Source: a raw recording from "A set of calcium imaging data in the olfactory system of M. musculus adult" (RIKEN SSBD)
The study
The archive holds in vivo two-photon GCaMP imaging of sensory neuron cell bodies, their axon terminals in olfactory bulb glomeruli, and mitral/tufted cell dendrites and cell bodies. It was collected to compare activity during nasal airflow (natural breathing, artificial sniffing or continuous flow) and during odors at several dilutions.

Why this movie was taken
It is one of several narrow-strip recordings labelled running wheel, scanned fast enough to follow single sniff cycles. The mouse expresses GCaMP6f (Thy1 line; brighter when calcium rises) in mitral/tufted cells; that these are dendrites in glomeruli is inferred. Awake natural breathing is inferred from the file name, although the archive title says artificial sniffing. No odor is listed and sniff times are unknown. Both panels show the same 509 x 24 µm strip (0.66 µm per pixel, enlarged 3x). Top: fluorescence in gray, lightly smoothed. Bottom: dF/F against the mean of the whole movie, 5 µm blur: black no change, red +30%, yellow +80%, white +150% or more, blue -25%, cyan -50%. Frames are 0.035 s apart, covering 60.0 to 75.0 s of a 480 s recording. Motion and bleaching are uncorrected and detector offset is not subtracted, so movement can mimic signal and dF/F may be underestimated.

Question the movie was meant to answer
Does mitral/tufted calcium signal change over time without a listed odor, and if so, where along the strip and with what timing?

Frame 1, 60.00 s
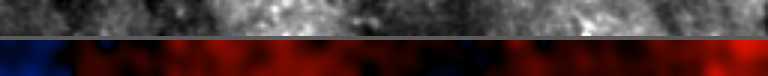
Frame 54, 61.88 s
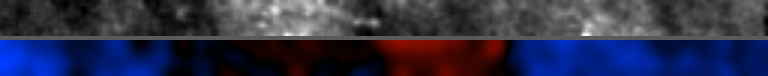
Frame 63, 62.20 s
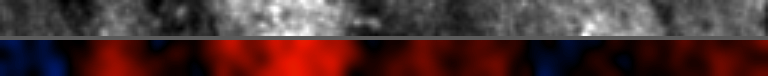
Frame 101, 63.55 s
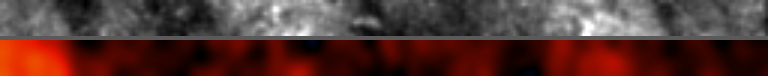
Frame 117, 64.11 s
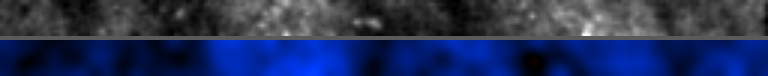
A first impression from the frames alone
The end glomerulus may alternate between high and low states about every 6 to 7 s. Seen: the end territory is low at about 60.4 to 62.1 s, raised from 62.5 to 65.9 s despite brief dips such as 64.11 s, low at about 66.6 to 68.2 s, raised with large pulses at 69.5 to 71.2 s, then the quietest from 72.4 s. Its two strongest epochs are about 7 s apart and its low epochs about 6 s apart. The notes treat these as separate waxing and waning episodes. Its fast pulses are also more than twice as large in the high state (notes). Inference: a slow gain control, from arousal, running bouts, local inhibition or ambient odor, could set how strongly this glomerulus answers each sniff. A slow absorption or focus change of 20 to 40% would scale pulses by about that fraction and would not double them. About two cycles cannot establish a period.

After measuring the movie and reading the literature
One glomerulus's sniff signal slowly swells and fades
In an awake mouse given no listed odor, one of six smell-relay patches in view brightened and dimmed over seconds and its breath-by-breath flicker grew and shrank roughly in proportion, but 15 seconds is too short to show that this repeats on a 6 to 7 second cycle.

The tests that would settle this (spectrum of all 480 s, sniff, wheel and pupil traces, a calcium-insensitive channel) cannot be run on the 15 s supplied.

One of six territories in this strip, the glomerulus cut by the left edge, does what the reader saw, apart from the cycle. It is dim until about 62.2 s, bright until about 66 s, dimmer to 68 s, brightest at 69.9-71.8 s and dimmest after 72.4 s. All its parts move together and the change stops at its border. Landmarks elsewhere are steady and image shifts are a fraction of a pixel. Mitral/tufted calcium is the best reading.

The idea of a cycle fails. The middle trough is partly shared by the strip; with that divided out it is 0.92 of the mean, against 0.73 and 0.70 in the outer lows. Two unequal humps remain. Red noise of similar memory equals the 6.5 s autocorrelation peak in 10-24% of runs. Excerpting 15 s can make two humps look like a rhythm.

The ripple near 6 Hz, probably sniffing, doubles when the territory is bright, in both humps, and beyond every circular shift tried. The reader took this to exclude simple scaling, because brightness changes by only 20-40%. That figure is compressed by detector offset. With offset removed, brightness changes nearly two-fold and ripple follows it with exponent about 1.0-1.2 overall, which meets one of the reader's refutation criteria; within single humps it is 1.2-1.3, which leaves room for some extra gain. Proportionality cannot separate a gain control from one fluctuating drive whose bursts add up to the mean, nor alone exclude optical scaling.

What survives is size and specificity. No other territory among 19, in four movies, has a strip-independent slow swing more than about half as large (0.063 against 0.122), and the rest of the strip's ripple does not follow this level (rho -0.02). Level-ripple coupling itself is not unique: 3 of 19 show it weakly. The adjacent territory partly co-varies, and two of four transitions coincide with strip-wide changes. The cause is untested: receptor input such as faint odor, local inhibition and centrifugal input all remain possible.

The record is silent and the probable source paper could not be read. The nearest work opened shows glomerulus-specific slow rhythms in the awake accessory bulb; others show stable glomerulus-specific basal activity, sniff-locking without odor and seconds-long rises in mitral firing after basal forebrain stimulation. New, if it repeats, is the joint change of level and sniff-rate ripple in one main-bulb glomerulus. One example supports only modest interest.

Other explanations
Probabilities overlap, because 2, 3 and 5 can be mechanisms of the main description.
1. True oscillation near 0.15 Hz: about 5%. For: autocorrelation peak at 6.5 s. Against: reached by 10-24% of red-noise surrogates; middle trough partly shared with the strip. Deciding test (480 s) cannot be run.
2. Slow gain control acting on each sniff, separate from tonic drive: about 15%. For: ripple doubles; within-hump exponents 1.23-1.33. Against: near-proportionality is given equally by one fluctuating drive.
3. Indicator nonlinearity, constant sniff input on a changing tonic level: about 15% as main cause. For: GCaMP6f is supralinear at low calcium (established knowledge). Against: a Hill coefficient near 2.3 predicts an exponent about 0.6 (inference); measured 1-1.3, although 0.6 if true background is at g = +0.03.
4. Focus, absorption or blood-volume scaling: about 5%. For: proportional scaling is what it predicts, and the first reader's argument against it fails once offset is removed. Against: needs an almost two-fold change with a sharp territory edge, tiny shifts and steady landmarks. Not excluded; no calcium-insensitive channel.
5. Bulb-wide running, arousal or sniff-vigor change: about 15% as sole cause. For: the 62.3 s rise and 66.35 s fall coincide with strip changes of +30% and -24%. Against: the 68.5 and 71.9 s crossings do not (-11%, +2%), and a strip-wide event at 73.9 s lifts the end territory only briefly.

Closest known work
NEAREST OPENED: PMC7244196 (passages): glomerulus-specific infra-slow mitral calcium rhythms in awake mice, dominant 0.14-0.60 Hz. Same: single-glomerulus slow mitral calcium changes at rest, similar time scale. Differs: accessory bulb, where activity does not follow breathing, and established periodicity. Left as new: in one main-bulb glomerulus, the slow change comes with a matching change in sniff-rate ripple; no period.
PMC13116878 (passages): awake main bulb; glomerulus-specific basal calcium from receptor input, airflow and cholinergic fibres; ongoing fluctuations in active glomeruli (Figure S3, not viewed). Differs: ratiometric sensor at 4-8 Hz; passages read give no ripple-amplitude analysis.
PMC7378796 (passages): sniff-locked GCaMP6f and membrane potential without odor, awake and anesthetized. Same: ripple. Differs: averaged over sniffs.
PMC3610170 (passages): awake mitral/tufted signals vary and are predictable from sniffing. Differs: odor trials, shared fluctuations.
PMC3778317 (passages): basal forebrain stimulation raises mitral/tufted firing for 2-35 s, burst pattern retained. Differs: stimulated, anesthetized, single units.
PMC3432043 (not opened; abstract opening): respiration-related discharge depends on excitability state; anesthetized rat.

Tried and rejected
Periodicity against AR(1) surrogates, raw and strip-normalised: no excess, with a planted sinusoid as positive control. Sniff-rate change: rates do not separate the states. Motion: too small. Bistability: histogram clusters low with a minor excess near 1.2, not formally tested. My first statement that level-ripple coupling is absent elsewhere was too strong: a smoother measure with circular shifts finds weak coupling in 3 of 19 other territories. Ripple against level without offset correction (exponent 2.0) was judged misleading. The offset is approximate: smoothed, compressed display data, added read noise, inconsistent intercepts in other movies (+0.04 to -0.12).
Processing: the strip is an excerpt of 15 s, and excerpting can make two humps look like a cycle. The movie-mean baseline and undeducted offset compress dF/F and produced the 'disproportionate' pulses. Neither creates the humps, which are in the gray panel with fixed contrast. Split-half ripple excludes independent pixel noise.

